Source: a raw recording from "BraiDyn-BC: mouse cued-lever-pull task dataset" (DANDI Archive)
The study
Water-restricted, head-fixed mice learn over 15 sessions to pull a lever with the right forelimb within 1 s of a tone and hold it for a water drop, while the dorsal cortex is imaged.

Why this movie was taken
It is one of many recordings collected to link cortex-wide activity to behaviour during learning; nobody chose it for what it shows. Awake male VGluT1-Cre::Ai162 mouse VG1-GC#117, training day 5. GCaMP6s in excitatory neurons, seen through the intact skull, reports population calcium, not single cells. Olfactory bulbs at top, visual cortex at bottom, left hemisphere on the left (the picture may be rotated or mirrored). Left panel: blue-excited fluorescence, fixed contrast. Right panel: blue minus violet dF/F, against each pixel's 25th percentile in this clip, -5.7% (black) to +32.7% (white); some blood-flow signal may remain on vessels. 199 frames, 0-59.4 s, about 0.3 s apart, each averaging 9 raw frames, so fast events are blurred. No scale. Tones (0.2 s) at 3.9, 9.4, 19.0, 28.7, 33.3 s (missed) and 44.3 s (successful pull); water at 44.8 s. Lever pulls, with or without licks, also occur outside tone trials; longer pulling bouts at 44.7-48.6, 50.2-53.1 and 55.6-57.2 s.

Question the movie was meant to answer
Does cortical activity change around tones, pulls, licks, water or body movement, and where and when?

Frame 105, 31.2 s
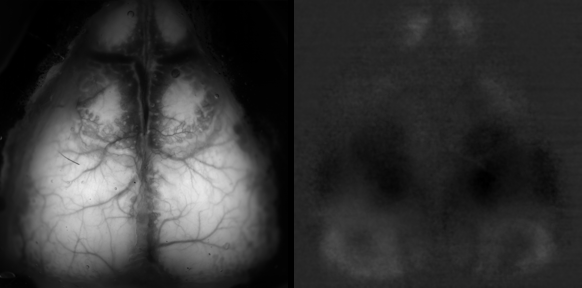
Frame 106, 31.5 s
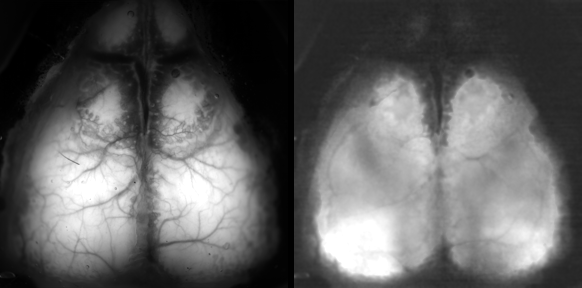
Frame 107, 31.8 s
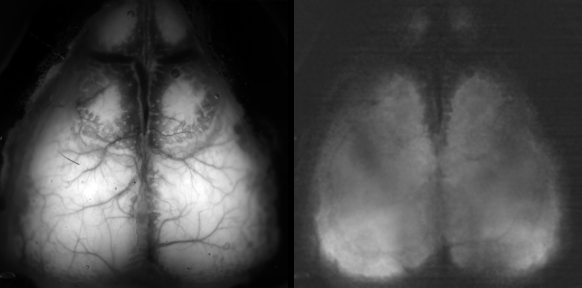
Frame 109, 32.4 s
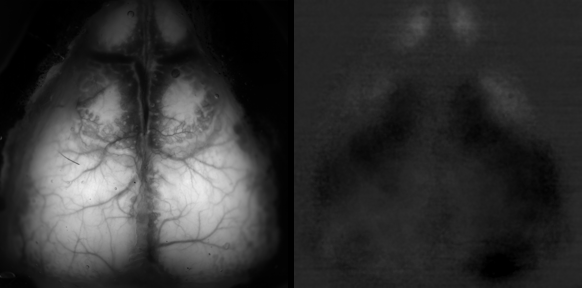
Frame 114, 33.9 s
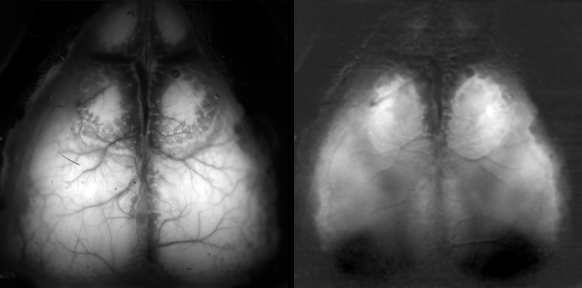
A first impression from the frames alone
Train of brief bilateral synchronous discharges in a nearly still mouse, with the focus jumping between visual and frontal cortex. Seen: bursts rise within one or two frames and are nearly gone 0.6-0.9 s later, with no logged pull or lick. The last four peaks (30.6, 31.5, 32.7, 33.9 s) are 0.9-1.2 s apart, and the visual peaks at 30.6 and 31.5 s exceed the dF/F scale. Known: some GCaMP6 lines show interictal-like flashes with similar spacing, but these are usually weak in visual cortex and were not seen in another Slc17a7-driven line (PMC5604087). Inference: this may be aberrant synchrony with an unusual visual focus in VGluT1-Cre::Ai162, or a physiological low-arousal synchronous state. Either matters for anyone using these recordings to link cortex to behaviour.

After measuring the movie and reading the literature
Brief visual and frontal bursts in still mouse
During a 10-second pause in lever pulling, one mouse's cortex produced two-sided activity bursts of about half a second, some only a second apart, in visual areas, frontal-lateral areas or both; their cause could not be tested, and such pull-free two-sided bursts were rare in the other clips.

The tests that would name the cause (30 Hz traces, pupil and face video, LFP) could not be run here, so the cause is untested.

A thirsty mouse in a lever task stopped pulling for ten seconds (24.7-35.1 s) and missed two tones. All five bursts the reader listed are there: visual areas rise 22-34 points of dF/F at 30.6, 31.5 and 32.7 s, frontal areas 22-28 at 26.7, 31.5 and 33.9 s. A weaker one at 30.0 s makes five events 0.6-1.2 s apart; 26.7 s is separate.

These are calcium signals. Blue fluorescence alone carries them; violet, recovered by subtraction, barely moves at the peaks, and over left visual cortex it then falls until about 35 s, as blood volume would after activity. Faint embossed edges suggested head movement. They are better explained by image registration: aligning a still frame with the activity painted on predicts the 0.1-0.3 px shifts (r=0.90, slope 0.98). Clipping and nine-frame averaging hide the true height and width, but did not create the bursts.

Two patterns recur, visual plus midline, and frontal-lateral with dark visual cortex; 31.5 s combines them. The frontal-lateral pattern also appears at logged pulls (r=0.91-0.94).

Counts limit the claim. Two-sided bursts away from pulls and licks number 6 in 28.2 s here, against 2 in 78 s in four other awake clips (one each in mice 63 and 48, none in mouse 105 or in this mouse a day earlier). More than 1.5 s from pulls and licks it is 4 in 16.5 s against 0 in 18.3 s. The dense train is seen in one clip only, and not under anaesthesia.

The nearest known case, PMC5604087, describes interictal-like events of similar size, symmetry and spacing in other GCaMP6 lines, but antero-lateral and stereotyped, usually weaker in visual cortex; Ai162 was not tabulated. Width cannot decide, because 0.3 s averaging leaves 0.2-0.5 s open. The data paper says its animals showed no aberrant short, large events, citing a figure I could not see.

I favour ordinary synchronous activity of quiet or drowsy wakefulness (55%, inferred). All 6 bursts here fall at low load, but so does 65% of the quiet time. Interictal-like activity (22%) and unlogged movement or tone responses (22%; 2 of 6 start within 1.2 s of a tone) remain open. For users of this clip, the pull-free pause is not a neutral baseline; I make no claim for the whole line.

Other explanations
1) Aberrant interictal-like events of the transgenic line, about 22%. For: more than 10% dF/F, bilateral, large area, 0.6-1.2 s apart, 6 in 28.2 quiet s (0.21 per s), against 0.5-1 s refractory and 0.1-0.5 Hz in PMC5604087; visual and frontal patterns each repeat (r=0.96, two examples each); concentrated in one mouse. Against: visual focus is unusual there; focus alternates; none in the same mouse a day earlier (15.3 quiet s, only 0.9 s of it far from pulls, so weak); the data paper reports a check with none. Width cannot separate the two at 0.3 s sampling.
2) Unlogged small movement (twitch, whisk, blink, saccade, sub-threshold pull) or response to the missed tone, about 22%. For: the frontal-lateral pattern matches pull frames; 2 of the 6 bursts (19.8, 33.9 s) start within 1.2 s of a tone; load is known only as 2 s means. Against: 4 of 6 do not follow a tone, load is low, and the image shifts that looked like movement are explained by registration. Video would decide.
3) Optical, motion, blood-flow or display artefact, about 1%. Against: blue/violet split, anatomical pattern, decay over 2-3 frames; the sub-pixel shifts look like a consequence of the activity.

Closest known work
Nearest: PMC5604087 (opened): interictal-like flashes in some GCaMP6 lines. Same: large, brief, bilateral, similar spacing. Differs: antero-lateral focus, usually weaker or infrequent in visual cortex, stereotyped; Slc17a7-Cre;Ai95 0/7, Slc17a7-Cre;Camk2a-tTA;Ai93 1/5; Ai162 is not in its tables. Left as new: one clip in VGluT1-Cre::Ai162 with visual as well as frontal bursts.
PMC12307678 (opened): same dataset; reports no aberrant events.
PMC6510533 (opened in part): ongoing bilateral fluctuations in widefield voltage and calcium signals, including Vglut1-Cre;Ai95. The passages read do not describe brief trains.
PMC6476345 (opened in part): two components alternating within synchronized states in rat laminar LFP; not mesoscale, not visual versus frontal.
PMC5550430 (opened in part): drug-induced interictal events in V1; induced, not spontaneous.
PMC12894671 (abstract only): 5-Hz visual-retrosplenial oscillations in awake mice; similar areas, different rate, and 5 Hz would be hidden by 0.3 s averaging.

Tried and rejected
Violet or subtraction origin: rejected. Movement as the source of the embossed edges: rejected as the simplest reading, after rigid registration of painted still frames reproduced the shifts (r=0.90, slope 0.98). Estimator bias as their source: rejected. Telling interictal from normal by width: not possible at 0.3 s. One train including 26.7 s: it stands 3.3 s apart. My first counts for mouse 48 (4 bursts) mixed one-sided with two-sided events; narrowed to 1. My first suggestion that other clips lack the train only for want of long pauses: weakened, since the four other awake clips hold 18.3 s more than 1.5 s from pulls and licks with no bilateral burst, though no single pause is as long.

